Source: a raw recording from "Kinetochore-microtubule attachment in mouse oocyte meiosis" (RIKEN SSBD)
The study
The authors image live mouse oocytes to ask how the stability of attachments between kinetochores and spindle microtubules is regulated in meiosis I, including the parts played by Aurora B/C kinases and the phosphatase PP2A-B56.

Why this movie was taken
It is one of many recordings of oocytes expressing mNeonGreen-Nsl1, PP2A-B56ε-mNeonGreen or PP2A-B56ε-mNeonGreen-Nsl1. Nsl1 is a kinetochore protein; joining the phosphatase subunit to it is presumably meant to place the phosphatase at kinetochores, with the other fusions for comparison. The file name lists only the two Nsl1 fusions; which one this oocyte had is not recorded. Left: fluorescence, green the fusion, magenta H2B-mCherry (chromosomes), a maximum projection of 17 planes 1.5 µm apart, so depth is lost. Right: transmitted light, middle plane only. 60 frames, about 15.1 min apart, 0 to 891.3 min from the first frame, whose stage is not recorded; faster events fall between frames. Field 30 µm, 0.068 µm per pixel. Whole-field jumps are probably microscope re-centring. Smoothed, gamma 0.8, fixed contrast per channel; bleaching uncorrected. Not chosen for its content.

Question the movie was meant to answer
Where is the green fusion over time, and how do the chromosomes behave, in an oocyte expressing it?

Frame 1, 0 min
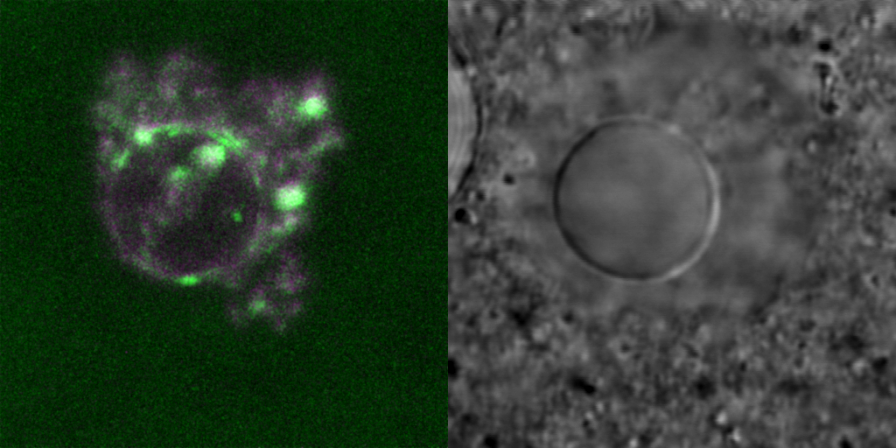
This is a fully grown mouse oocyte still in prophase I, its nucleus (the germinal vesicle) intact: a smooth nucleoplasm excludes the granular cytoplasm. The sharp sphere inside it, about 11 µm across, is the nucleolus, not the whole nucleus. H2B marks chromatin wrapped around it as a rim, with strands reaching into the nucleoplasm, an arrangement known from other work to accompany transcriptional silencing and readiness to resume meiosis.

The fusion is already concentrated on this chromatin. It forms several large foci on H2B-dense masses, plus flatter patches on the nucleolar surface. These are probably clustered centromeres: mouse centromeres lie near chromosome ends and gather in heterochromatin, and Nsl1 belongs to the Mis12 complex at the kinetochore base. Spots over the nucleolus could lie on its upper or lower surface, since depth is projected.

When meiosis resumes, Cdk1 normally drives envelope breakdown, 20 bivalents condense, and a spindle assembles without centrioles. Aurora B/C phosphorylates kinetochore proteins to loosen microtubule attachments; PP2A-B56 opposes this, stabilising them. Tethering phosphatase to Nsl1 would test whether shifting that balance alters alignment or segregation, while Nsl1 alone would serve as the comparison. Fusion position at this stage cannot tell which this oocyte carries.

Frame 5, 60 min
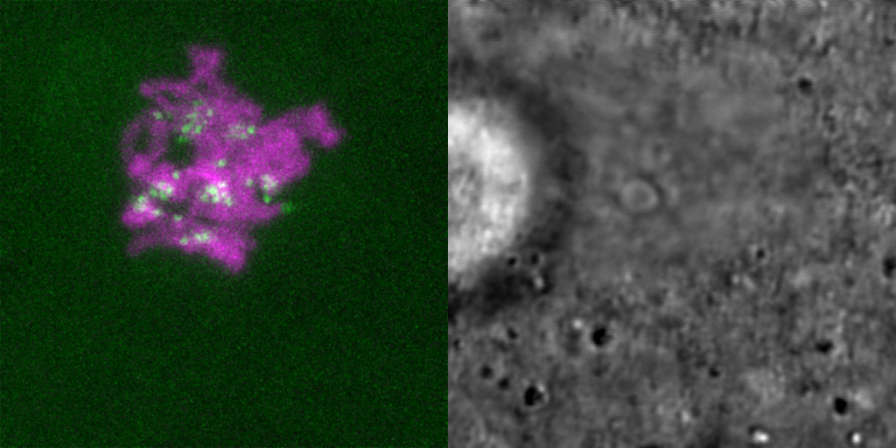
The oocyte has resumed meiosis, and its envelope breaks down between 45 and 60 min. Until 45 min the nucleoplasm keeps a boundary against the granular cytoplasm and the nucleolus is only slightly smaller. By 60 min both are gone, leaving a ring about 2.5 µm wide that could be a nucleolar remnant or an unrelated vesicle. Cdk1 activation probably drives this, releasing the lamina and dissolving the nucleolus together.

Chromatin has begun gathering into thicker arms by 45 min, then collapses into one dense mass with much stronger H2B signal. Condensation packs more histone per volume; cytoplasmic H2B-mCherry loading after breakdown might add to it. Individual bivalents are not yet resolvable.

The fusion's large foci and nucleolar patches start fraying into beads at 45 min and become dozens of small puncta, several still clustered. This supports the earlier centromere reading: clusters are probably resolving into individual kinetochores as their nucleolar and heterochromatin anchorage is lost. No ordered alignment is visible yet.

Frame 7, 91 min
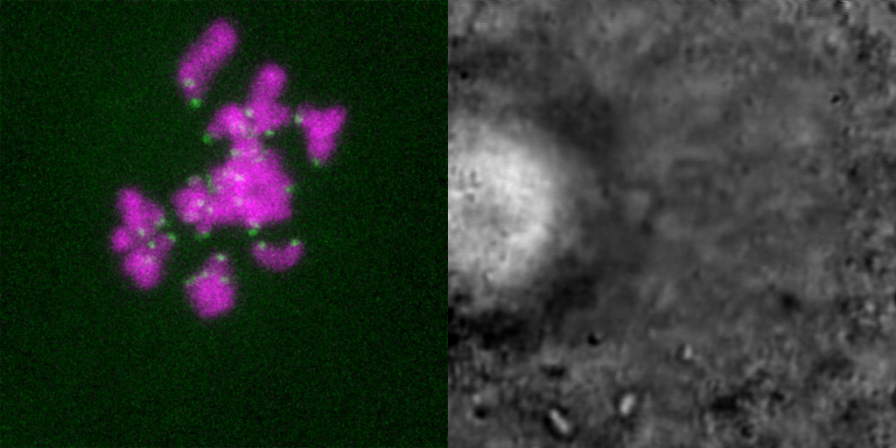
The oocyte is in early prometaphase I, its chromatin condensing and separating into individual chromosome bodies. At 76 min the mass is still joined but has thick, blunt projections. By 91 min several bodies have detached and the group spans about 20 µm, up from about 15 µm, around an unresolved core. Condensin compaction probably shortens and thickens the arms, while microtubule-based forces spread them.

The fusion's clusters have largely dispersed into single foci at chromosome tips and edges. One small, curved body carries a focus at each end, as expected for a bivalent whose two homologous kinetochores sit near its ends. This strengthens the kinetochore reading.

Most outlying bodies have their foci on the side facing the group, with arms pointing outward. In other mouse oocytes, an early microtubule ball pushes arms outward, and that may be happening here, though microtubules are unlabelled. There is no metaphase plate yet, and the foci show neither whether attachments are stable nor which fusion is present.

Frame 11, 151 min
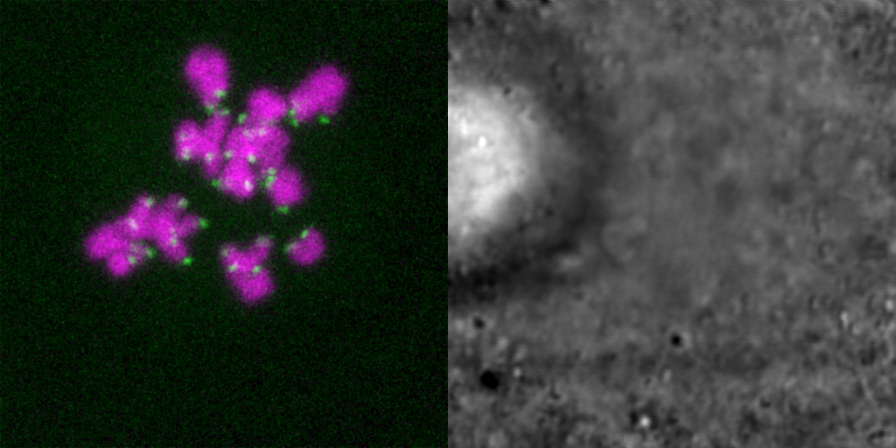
The oocyte is still in prometaphase I, rearranging its chromosomes around a central space rather than aligning them. The core loosens progressively until, by 151 min, distinct lobes can be made out in it. Neighbours keep shifting: two separate bodies at 106 min join a larger group by 136 min. The whole set still spans about 20 µm, so dispersal has largely levelled off.

The fusion stays in discrete foci, and many on the lower and outer bodies face the chromosome-poor centre while their arms point away. This strengthens the idea of an early microtubule ball, with arms probably pushed outward and kinetochores held near its surface, perhaps by lateral contacts.

The small curved bivalent keeps both foci on its inward side. Their spacing fluctuates around 1.5–2.6 µm in projection, with no sustained stretching that would suggest opposing pulls on homologues. The outlying rod becomes shorter and rounder, through compaction or tilting. Neither shows whether phosphatase is tethered here.

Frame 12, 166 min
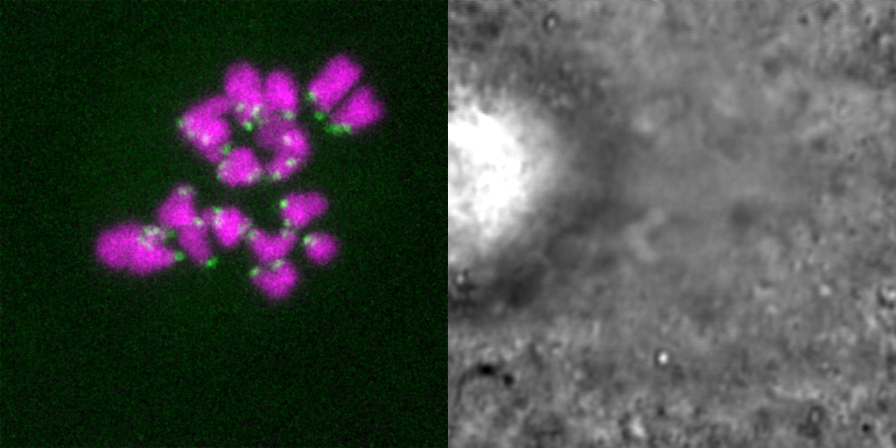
The oocyte is still in prometaphase I, and its bivalents are sorting into individually recognisable bodies. The dense core of 151 min has opened into a loose ring around a small gap, although the whole set still spans about 20 µm. About 15 bodies can now be distinguished, with some overlap remaining. Compaction and microtubule-based forces are probably separating entangled arms.

The elongated outlying mass resolves into two parallel rods. Each carries foci at or near its inner end, roughly a pair per rod, so these are more likely two neighbouring bivalents than separated homologues.

The fusion remains at discrete foci. Many bodies above and below the chromosome-poor space point their foci towards it, further supporting arms directed outward from a microtubule ball, though several foci inside the ring do not fit that simple pattern. The small bivalent's foci now lie less than 1 µm apart in projection, perhaps through rotation, so it shows no sign of opposing pulls yet.

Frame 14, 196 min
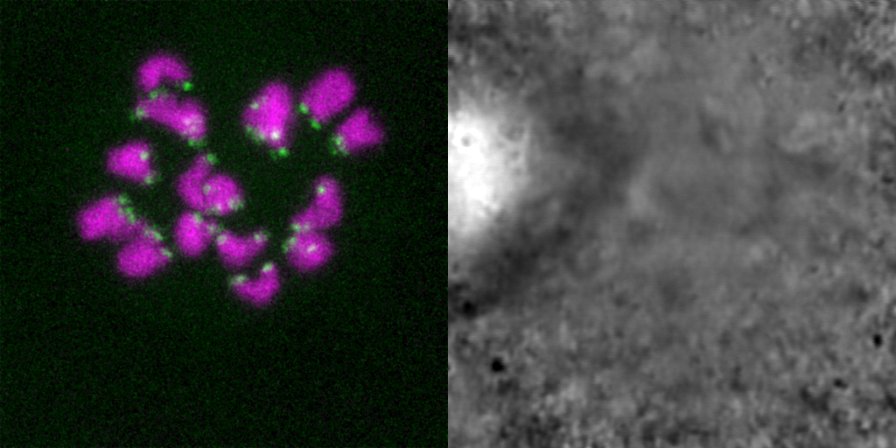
The oocyte is still in prometaphase I, redistributing its bivalents from two clumps into a broad, irregular ring. The upper cluster breaks open by 181 min, and by 196 min its members lie apart around an enlarged chromosome-poor space. The whole set still spans about 20 µm, so this is rearrangement more than expansion.

Several bivalents now show clear V or crescent shapes, with an Nsl1-fusion focus near each tip and the arms bowed outward. Most peripheral foci face the interior, which strengthens the microtubule-ball reading: arms are probably pushed out while kinetochores engage its surface. In other mouse oocytes, chromosomes form a ring-like belt around the early spindle before aligning. This could be one seen roughly along the spindle axis, but a few bodies project inside it and microtubules are unlabelled.

The V-shaped bivalents' foci sit roughly 2–3 µm apart on the same inward side, giving no clear evidence of bipolar stretching. The fusion stays kinetochore-like, but its identity remains unresolved.

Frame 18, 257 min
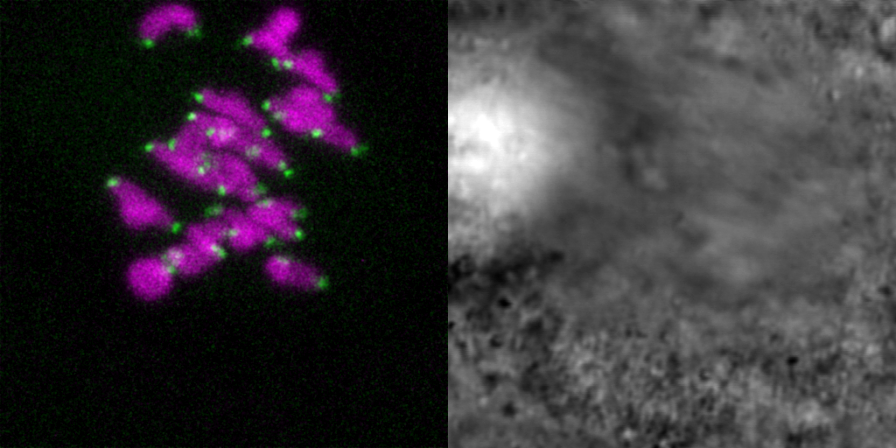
The spindle is becoming bipolar, and many bivalents are now being stretched along a common axis. At 211 min most kinetochore foci still face the interior; by 227 min one bivalent is a straight rod with foci at opposite ends, and by 242 min another has its end foci almost 7 µm apart. At 257 min several lie parallel with tip foci about 5 µm apart, against 2–3 µm in the earlier V shapes. This is the first good evidence of opposing pulls on homologues, resisted by chiasmata. It comes about 3 h after envelope breakdown, soon after the 2.4 h reported for spindle elongation in other mouse oocytes [PMC4319955].

Faint streaks parallel to the bivalents appear in the granule-poor region by 242 min, probably spindle fibres. Chromosomes have filled much of the central space, forming a loose band across this axis rather than a tight plate. One V-shaped bivalent still lies outside with both foci facing the group. Rotation of an already elongating spindle may contribute to the apparent stretching.

Kinetochore foci of the fusion are now about 1.7 times as bright as at 91 min, while its diffuse signal has faded to about a fifth. More fusion has probably loaded onto kinetochores, although bleaching of the soluble pool or changed illumination could contribute. Stretch implies force-bearing attachments, but not how stable they are, or whether PP2A-B56 is tethered.

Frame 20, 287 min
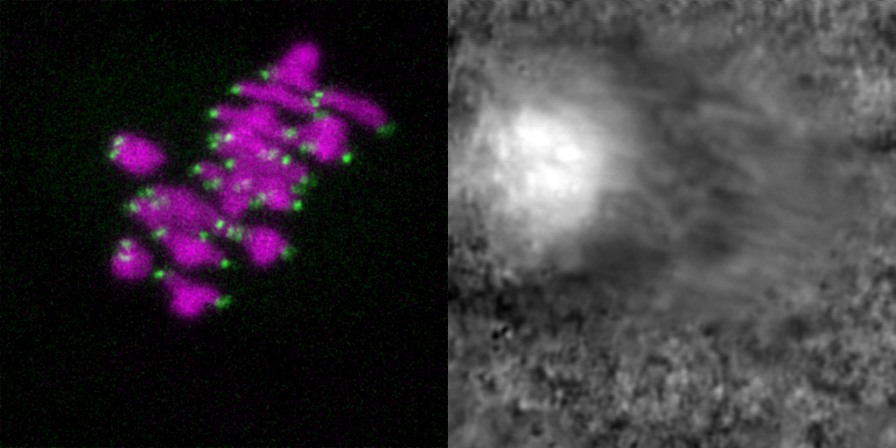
The oocyte now has most of its bivalents aligned on a bipolar spindle, but some are not holding position. The bivalent that lay outside as a V at 257 min has straightened by 272 min, its foci going from about 3 to 5.5 µm apart, consistent with its homologues gaining opposing attachments. Neighbours join it in a tighter band of parallel, stretched bivalents, and clearer streaks along the same axis strengthen the spindle-fibre reading.

At 272 min one bivalent sits several micrometres off the band toward one pole. By 287 min it is no longer isolated there and has probably rejoined, while two rounded bivalents now lie at the opposite edge. One carries both foci on its outward, poleward side, suggesting that both homologues are pulled to one pole, though tilt is possible.

Such excursions probably reflect attachments being lost and remade, as Aurora-dependent correction would allow. They do not reveal whether phosphatase is tethered; the fusion stays at kinetochores.

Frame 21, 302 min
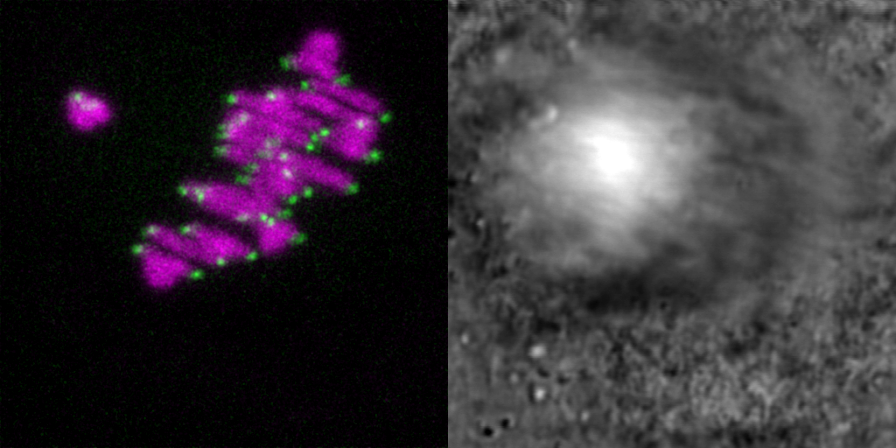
The oocyte is now pulling one bivalent far off an otherwise tightening metaphase band. The rounded body that sat just outside the band at 287 min, both foci facing the pole, is probably the one now isolated, the clear space between it and the nearest band chromatin widening from about 1 to nearly 7 µm. Its foci lie about 1 µm apart, still off-centre toward the outward side. This strengthens the reading that both homologues are attached to the same pole; tilt alone would not carry it away. An unpaired univalent with two sister kinetochores is another possibility, as the body's two homologues cannot be resolved.

The other rounded outlier is no longer separate and has probably rejoined the band, where most bivalents stay stretched with end foci about 5–6 µm apart, parallel to the spindle-fibre streaks.

The outcomes therefore differ between neighbours: one is probably corrected, one persists. Its poleward attachment may be too stable to release, or has simply not yet been corrected; the fusion's identity remains unresolved.

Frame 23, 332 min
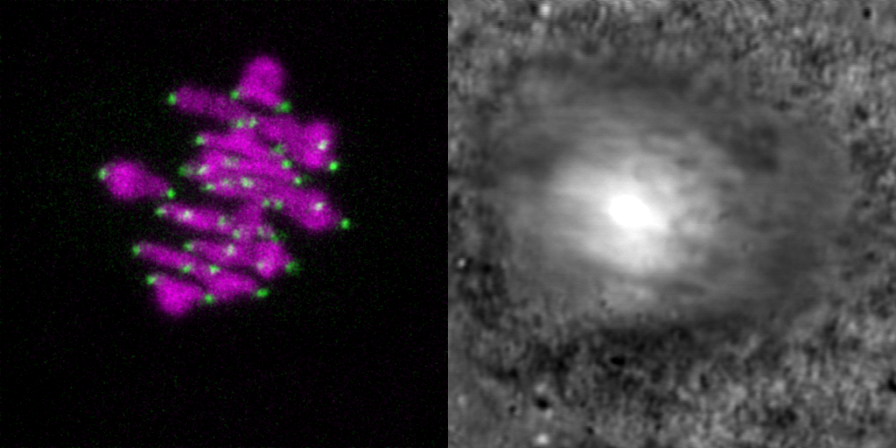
The oocyte has corrected its stray bivalent. By 317 min the rounded body has become a teardrop, with one kinetochore facing the near pole and the other on a chromatin tail reaching toward the band; its foci have already parted from about 1 to 4 µm, and its gap from the band has shrunk from nearly 7 to about 3 µm. By 332 min the foci lie nearly 5 µm apart and the tail almost touches the band. One homologue has probably released its poleward attachment and captured fibres from the opposite pole. This strengthens the same-pole reading at 302 min and makes a univalent unlikely. It also argues that the attachment was not too stable to release.

Correction is not finished across the spindle. On the opposite edge, two rounded bodies now carry both foci on their poleward side, about 1.5–2 µm apart. They may be syntelic, although overlap could hide other kinetochores. The remaining bivalents stay stretched along the fibre streaks, with no homologue separation. Correction is possible with either fusion, so its identity remains unresolved.

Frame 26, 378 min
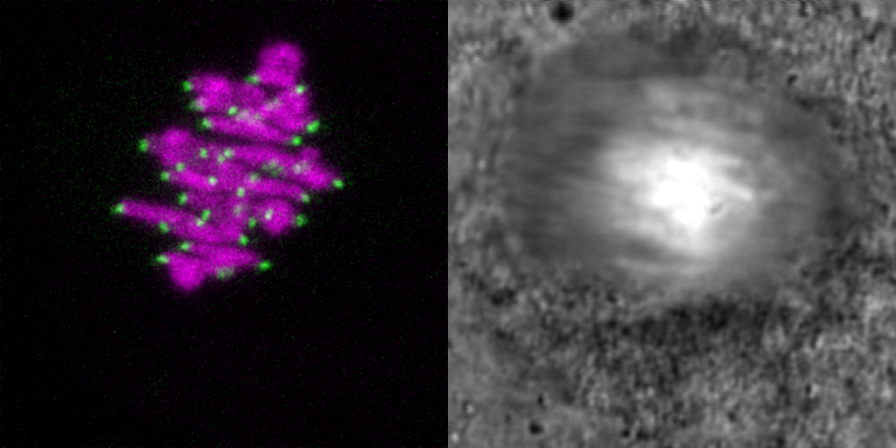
The oocyte now has no stray bivalent, but its metaphase band is still being adjusted. The teardrop corrected at 332 min merges with the band by 347 min, so its recovery has held. Of the two rounded bodies that looked syntelic, the one nearer mid-band probably joins its neighbours. The other still seems to have both foci poleward, about 2.5–3 µm apart at 378 min, so it remains unresolved among overlapping chromosomes.

Another bivalent lower on that edge stands out at 347–363 min, with one focus poleward and one on an inward tail, nearly 4 µm apart. By 378 min it lies closer in, with its likely foci only about 2 µm apart. Its tension may be fluctuating, or it may have tilted.

At both rims of the plate, bivalents keep foci facing opposite poles while chromatin bulges outward, probably because their arms are pushed out of the spindle. Homologues remain joined, and the fusion stays at kinetochores. Ongoing movement suggests attachments are not locked, though it does not identify the fusion.

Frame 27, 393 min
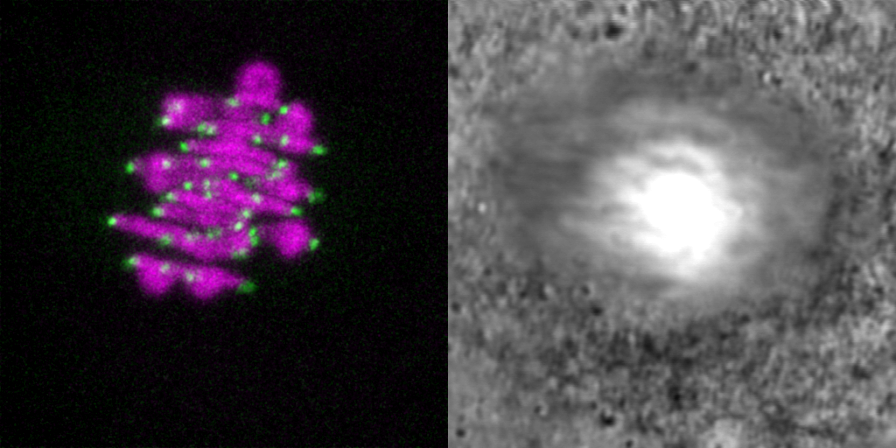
The oocyte remains in metaphase I, keeping most bivalents under tension while a few at the edges keep adjusting. The rounded bivalent near one rim, whose likely foci were only about 2 µm apart at 378 min, now has one kinetochore facing its near pole and a thin chromatin tail reaching back to inner foci about 4 µm away. If those belong to it, its stretch has returned, so it is probably still bi-oriented with fluctuating tension. Tilting, or a neighbour's kinetochore lying there, could look similar.

The unresolved body higher on that edge now has one focus on its inward side and another poleward, about 3.5 µm apart, which weakens the syntelic reading, though overlap still prevents pairing them securely.

At the rim beside the tailed bivalent, two chromatin bulges with four foci now stand apart from the plate, probably two adjacent bivalents. Homologues remain joined, and the fusion stays at kinetochores.

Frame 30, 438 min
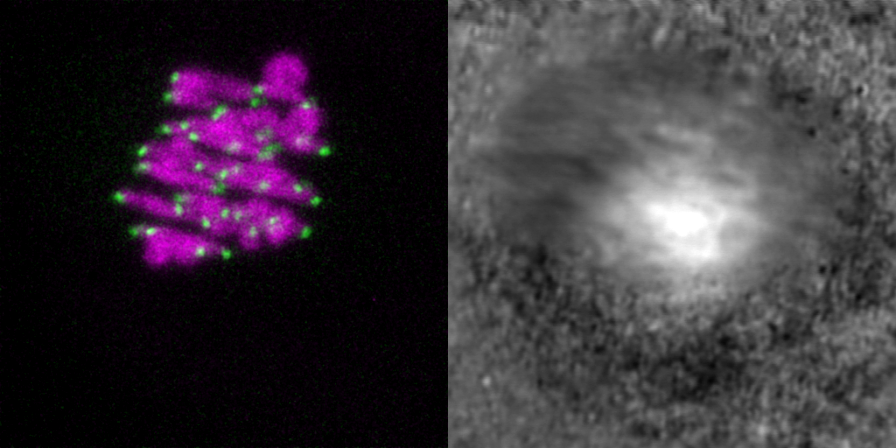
The oocyte remains in metaphase I, with edge bivalents moving back toward the band rather than escaping from it. The tailed bivalent closes its gap at 408 min and is continuous with the band by 423 min, its outer kinetochore still facing the pole; its bi-orientation has probably held.

At the adjacent rim, two bulges lie nearly end to end at 408 min, each with foci roughly 4–5 µm apart. By 438 min they overlap side by side, with two foci at each end, supporting the two-bivalent reading and suggesting both have shifted toward the midplane. At the opposite rim, a body rounds up at 408 min, then elongates until paired foci face opposite poles, about 5.5 µm apart. Regained tension or rotation could explain this, and each pair could belong to neighbouring bivalents or separated sister kinetochores.

The higher edge body remains unresolved. Homologues stay joined and the fusion stays kinetochore-localised, so anaphase has not begun; neither observation identifies the fusion.

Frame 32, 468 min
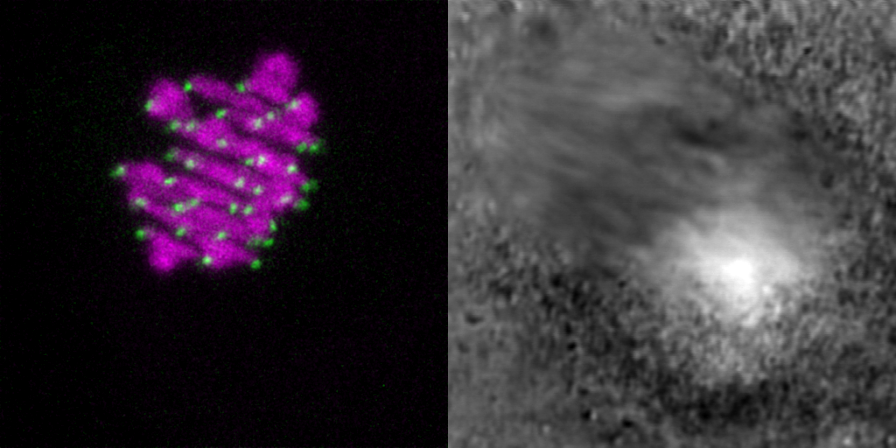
The oocyte holds metaphase I while its spindle turns as a unit. Bivalents and fibre streaks tilt together by roughly 10°, mostly by 453 min, without the band breaking up. Cytoplasmic forces or rolling of the oocyte could do this; the cortex is out of view, so migration toward it cannot be judged.

At the rim where paired foci faced each pole at 438 min, the chromatin separates into a rounded body and a neighbouring rod by 453 min. The two foci at one end, then little over 1 µm apart, now sit about 3 µm apart on different bodies. This favours neighbouring bivalents over separated sister kinetochores, though overlap hides some partners.

Parallel rods are easier to follow across the band, with many kinetochores facing the poles and homologues still joined. Nearly seven hours after envelope breakdown, the absence of anaphase is not clearly a delay, since other mouse oocytes often take seven to ten hours. The fusion stays at kinetochores and remains unidentified.

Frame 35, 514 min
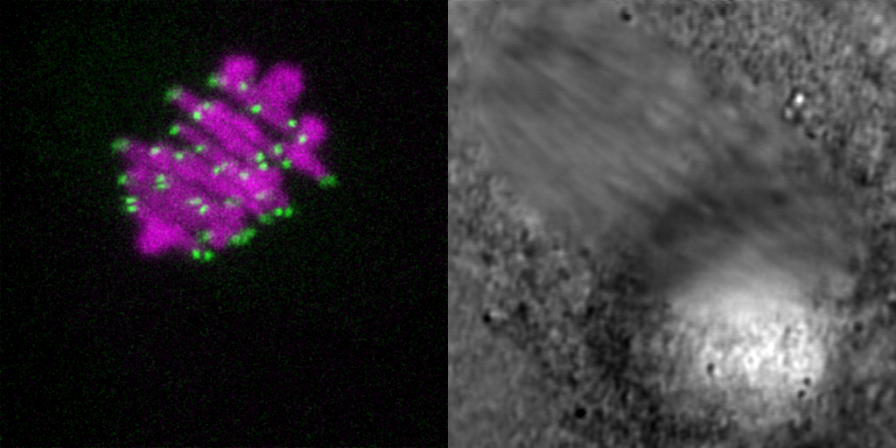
The oocyte holds metaphase I while its spindle keeps turning in the same direction. Bivalents and fibre streaks tilt together by roughly another 15°, the shift being clearest by 499 min.

The rounded body at the rim, isolated on one poleward side at 468 min, moves next to the opposite bulge, their centres closing from about 7 to 3 µm, mostly between 483 and 499 min. Whole-spindle rotation alone would not bring them together, so this bivalent has probably moved toward the midplane, though tilt in depth could contribute. Meanwhile, another bivalent puts out a narrow chromatin tip toward the opposite pole, ending in closely spaced foci beyond its neighbours, as expected under poleward tension.

Along the plate edges, several foci now appear as doublets about 0.5–0.8 µm apart, probably sister kinetochores side by side and facing the same pole; turning may have brought them into view.

Homologues remain joined about 7.5 h after envelope breakdown, and the kinetochore-localised fusion remains unidentified.

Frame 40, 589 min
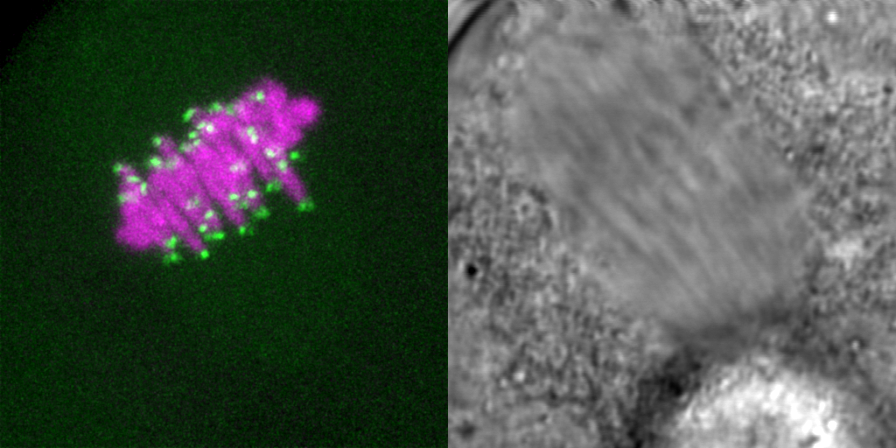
The oocyte tightens its metaphase plate while the spindle keeps turning and probably migrates toward the cortex. The cell edge enters view from 529 min, and the plate-to-edge distance falls by about 2 µm, leaving one pole close to the edge. The large, bright refractile sphere near the other pole, probably an oil drop left by microinjection, also draws away, but it has been drifting past the spindle for hours, so its retreat says little about the spindle's own movement. In other mouse oocytes actin drives migration, preparing an asymmetric division.

Bivalents and fibre streaks turn together by another 15–20°. Apart from the few farthest foci, the kinetochores' spread along the spindle axis narrows from about 10.5 to 8 µm and, by 574 min, many form two opposing rows. One chromatin tip protrudes again at 589 min, so positions still fluctuate, but homologues remain joined about 9 h after envelope breakdown.

Diffuse signal in the fusion channel creeps up across the cytoplasm from 529 min and jumps at 589 min, but not outside the cell. The jump coincides with brighter transmitted light and H2B, so it is probably partly illumination; more soluble fusion, autofluorescence or a shallower light path could explain the slower rise. Kinetochore foci persist, and the fusion remains unidentified.

